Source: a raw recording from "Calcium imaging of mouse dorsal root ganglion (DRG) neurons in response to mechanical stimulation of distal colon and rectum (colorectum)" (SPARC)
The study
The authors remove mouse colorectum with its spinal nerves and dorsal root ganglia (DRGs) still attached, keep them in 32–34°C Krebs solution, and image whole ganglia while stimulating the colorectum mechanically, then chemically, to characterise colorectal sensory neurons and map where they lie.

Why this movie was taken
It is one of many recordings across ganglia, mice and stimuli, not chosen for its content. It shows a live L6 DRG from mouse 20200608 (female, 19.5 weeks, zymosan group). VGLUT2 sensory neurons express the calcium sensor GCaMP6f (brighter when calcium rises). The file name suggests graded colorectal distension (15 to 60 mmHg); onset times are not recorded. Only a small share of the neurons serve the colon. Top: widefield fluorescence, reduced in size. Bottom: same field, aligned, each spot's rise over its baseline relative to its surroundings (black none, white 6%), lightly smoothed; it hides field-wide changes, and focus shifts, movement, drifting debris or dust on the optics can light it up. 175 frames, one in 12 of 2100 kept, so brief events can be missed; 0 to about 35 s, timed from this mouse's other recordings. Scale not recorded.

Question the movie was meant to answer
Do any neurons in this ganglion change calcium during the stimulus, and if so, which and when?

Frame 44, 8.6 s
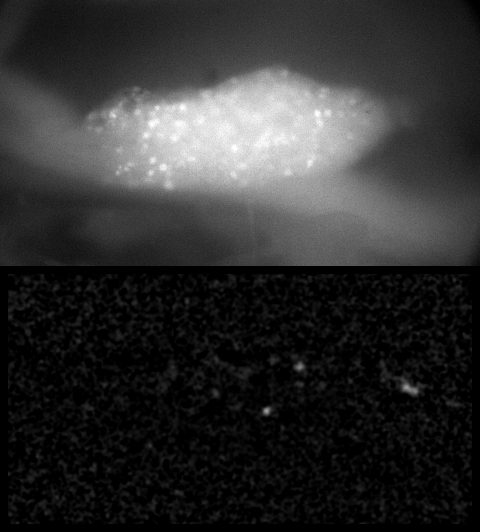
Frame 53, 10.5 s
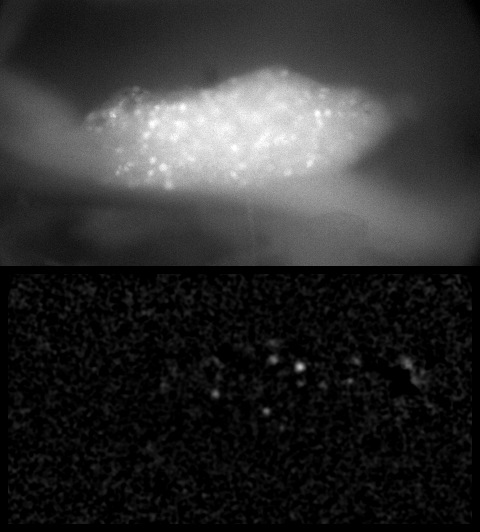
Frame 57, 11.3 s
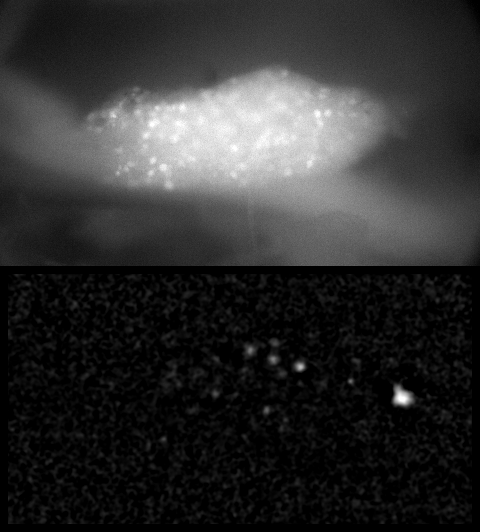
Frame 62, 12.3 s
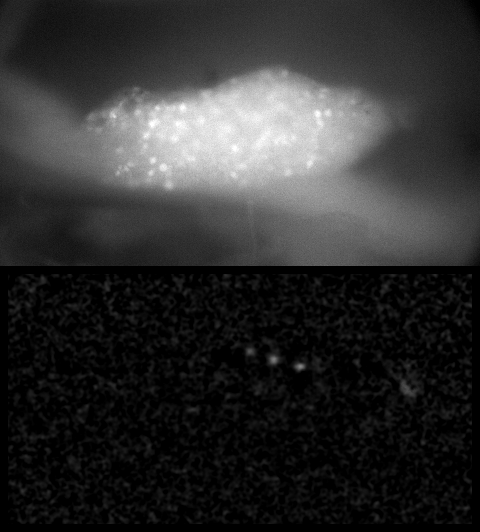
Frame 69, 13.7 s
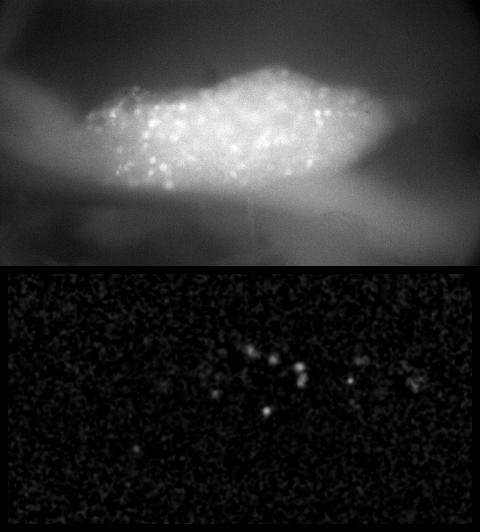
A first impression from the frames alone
Dominance passes between three touching neurons from wave to wave. Frames: the cell nearest the margin dominates wave 1. It shares early wave 2 with its inner neighbour, then drops out while that neighbour stays bright. In wave 3 the neighbour joins the cell between them, and that middle cell dominates wave 4. Established: in other work on mouse DRG, inflammation or injury increased coupled activation of adjacent neurons, partly through satellite-glia gap junctions. Inference: neighbours with different thresholds and adaptation are the simplest account. An orderly handover among touching cells in a zymosan mouse also fits cross-excitation or mutual suppression. Optical bleed between overlapping somata must be excluded first.

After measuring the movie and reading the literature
Three neighbouring gut-sensing neurons with different stretch preferences
In one recording, three neighbouring nerve cells take turns being brightest as the gut is probably stretched step by step, but a second stretch recording of the same cells does not repeat the sequence, so neurons with different sensitivity and fatigue explain it better than activity passing between them.

Untested first: no blocker, recorded pressures, full-rate frames or usable saline triplet was available. What drives these neurons, and whether inflammation matters, is inferred.

Sensory neurons serving the colon differ in the stretch they need and how long they keep firing. The question was whether three neighbouring cell bodies in one L6 ganglion pass activity along as stretch is repeated.

In the one movie where it was noticed, the change of ranking is real. After re-alignment and three-source unmixing of the fluorescence panel, four waves give 9, 7, 4, 4% in the outer cell, 6, 14, 14, 11% in the inner and 1, 5, 11, 16% in the middle. Inactive sites rarely exceed 2.8%. Smoothing and display scaling did not create this, because I used the fluorescence panel; bleed and lateral shifts are too small. Widefield projection and slow focus change could still alter amplitudes: the middle cell correlates -0.61 with vertical shift. Keeping one frame in twelve hides lags below 0.2 s.

'Passing' is not supported. The sequence repeats in 0 of 1 other distension movie: the middle cell leads all four waves and the outer is silent. In 2 of 4 movies an active neighbour fails to recruit the outer cell; in 1 of 4 all three fire together, against suppression. Onsets show no outer-to-inner-to-middle order. Nearby cells are not significantly more alike than distant ones in 0 of 4 movies reaching significance, though they were nominally more alike in two, and few pairs are close. A distant isolated cell matches the middle cell.

One result went the other way. The middle and inner cells resemble each other in 4 of 4 movies, with fast fluctuations among the most correlated pairs. Without frames near wave edges the fast correlation drops to -0.18 to 0.16, so shared stimulus timing explains that part. Slow coupling of this pair is not excluded.

The simplest account, about 80% likely and already the first reader's preferred one, is three afferents with different thresholds and adaptation. The source paper's 5-second pressure steps and low- and high-threshold classes fit. The nearest known work, PMC6513768, finds such classes in L6. Only this triplet's particular ranking is new.

Fixed thresholds are not enough: the middle cell and a distant look-alike moved from late- to first-wave responding between two runs, 2 clear cases of 22 responders. Sensitisation is possible, but run order, pressure and focal plane are uncontrolled.

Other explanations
1. Cross-excitation or glial coupling as the cause of the sequence, about 8%. For: M and B similar in 4 of 4 movies, partial r positive in 3 of 4 (-0.49, 0.45, 0.62, 0.53). Against: that partial r is negative in the very movie with the handover; no A-to-B-to-M lag at 0.2 s; no general neighbour effect in 4 movies; M-B fast coupling vanishes without wave edges. Weak or slow M-B coupling is not excluded.
2. Mutual suppression, about 4%. For: A-B -0.74 and M-B -0.51 within wave 3; A-M partial r -0.48 in the main movie. Against: A-M within waves is 0.29, -0.02, 0.44, 0.58; all three fire together in Lyr2_2s. Opposite slow trends give negative values without interaction.
3. Focus change altering amplitudes, about 6%. M correlates -0.61 and B -0.38 with vertical shift, and registration becomes jumpy later, so some amplitude change may be optical. Against: the 1 px shift control is far too small, A is visible in the Lyr2 shear movie, and A decays within a wave. Depth was not tested.
4. One cell or bleed mimicking three, about 2%: fit positions, leak tests. In Lyr2_3d B is a shoulder of M, its fitted position moving up to about 3 px, so B's amplitude there is uncertain.

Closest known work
Nearest opened: PMC6513768. Same laboratory, ex vivo L6 GCaMP6f, graded distension and shear, 791 lumbosacral neurons (718 in L6). Same: low- and high-threshold afferents in one ganglion, high-threshold somata clustered caudally and other classes widespread, so mixed neighbours are expected. Differs: no neighbour analysis or wave-to-wave adaptation in the passages read. Left as new: only this one triplet's overlapping ranking, in one movie.
PMC7991386 (opened): same classes and steps.
PMC4602093 (opened at search terms): review; in obstruction and inflammation models glial coupling around DRG neurons increases. It motivates the coupling reading but does not test it.
PMC9916822, PMC4549732 (abstracts only): dye coupling between neurons and neighbouring glia; cross-excitation in pain states.
Kim et al. 2016, coupled activation of adjacent DRG neurons: recalled; the PMC id tried was not in the open collection, so a lead only.

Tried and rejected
Not possible: blocker, saline triplets, full-rate lags, depth. Rejected for the main movie: one moving cell, bleed, lateral misregistration. Neighbour similarity: rho 0.05, p 0.48, and 4 pairs under 12 px with permutation p 0.79; pairs under 20 px in 4 movies, 0 of 4 significant for raw, shared-signal-removed or fast correlation. Near pairs were nominally more alike (raw) in 2 of 4 movies. M-B fast correlation looked special until wave edges were removed. Power is low, and shared stimulus drives every correlation. Saline L6 peaks were largely rings or noise.

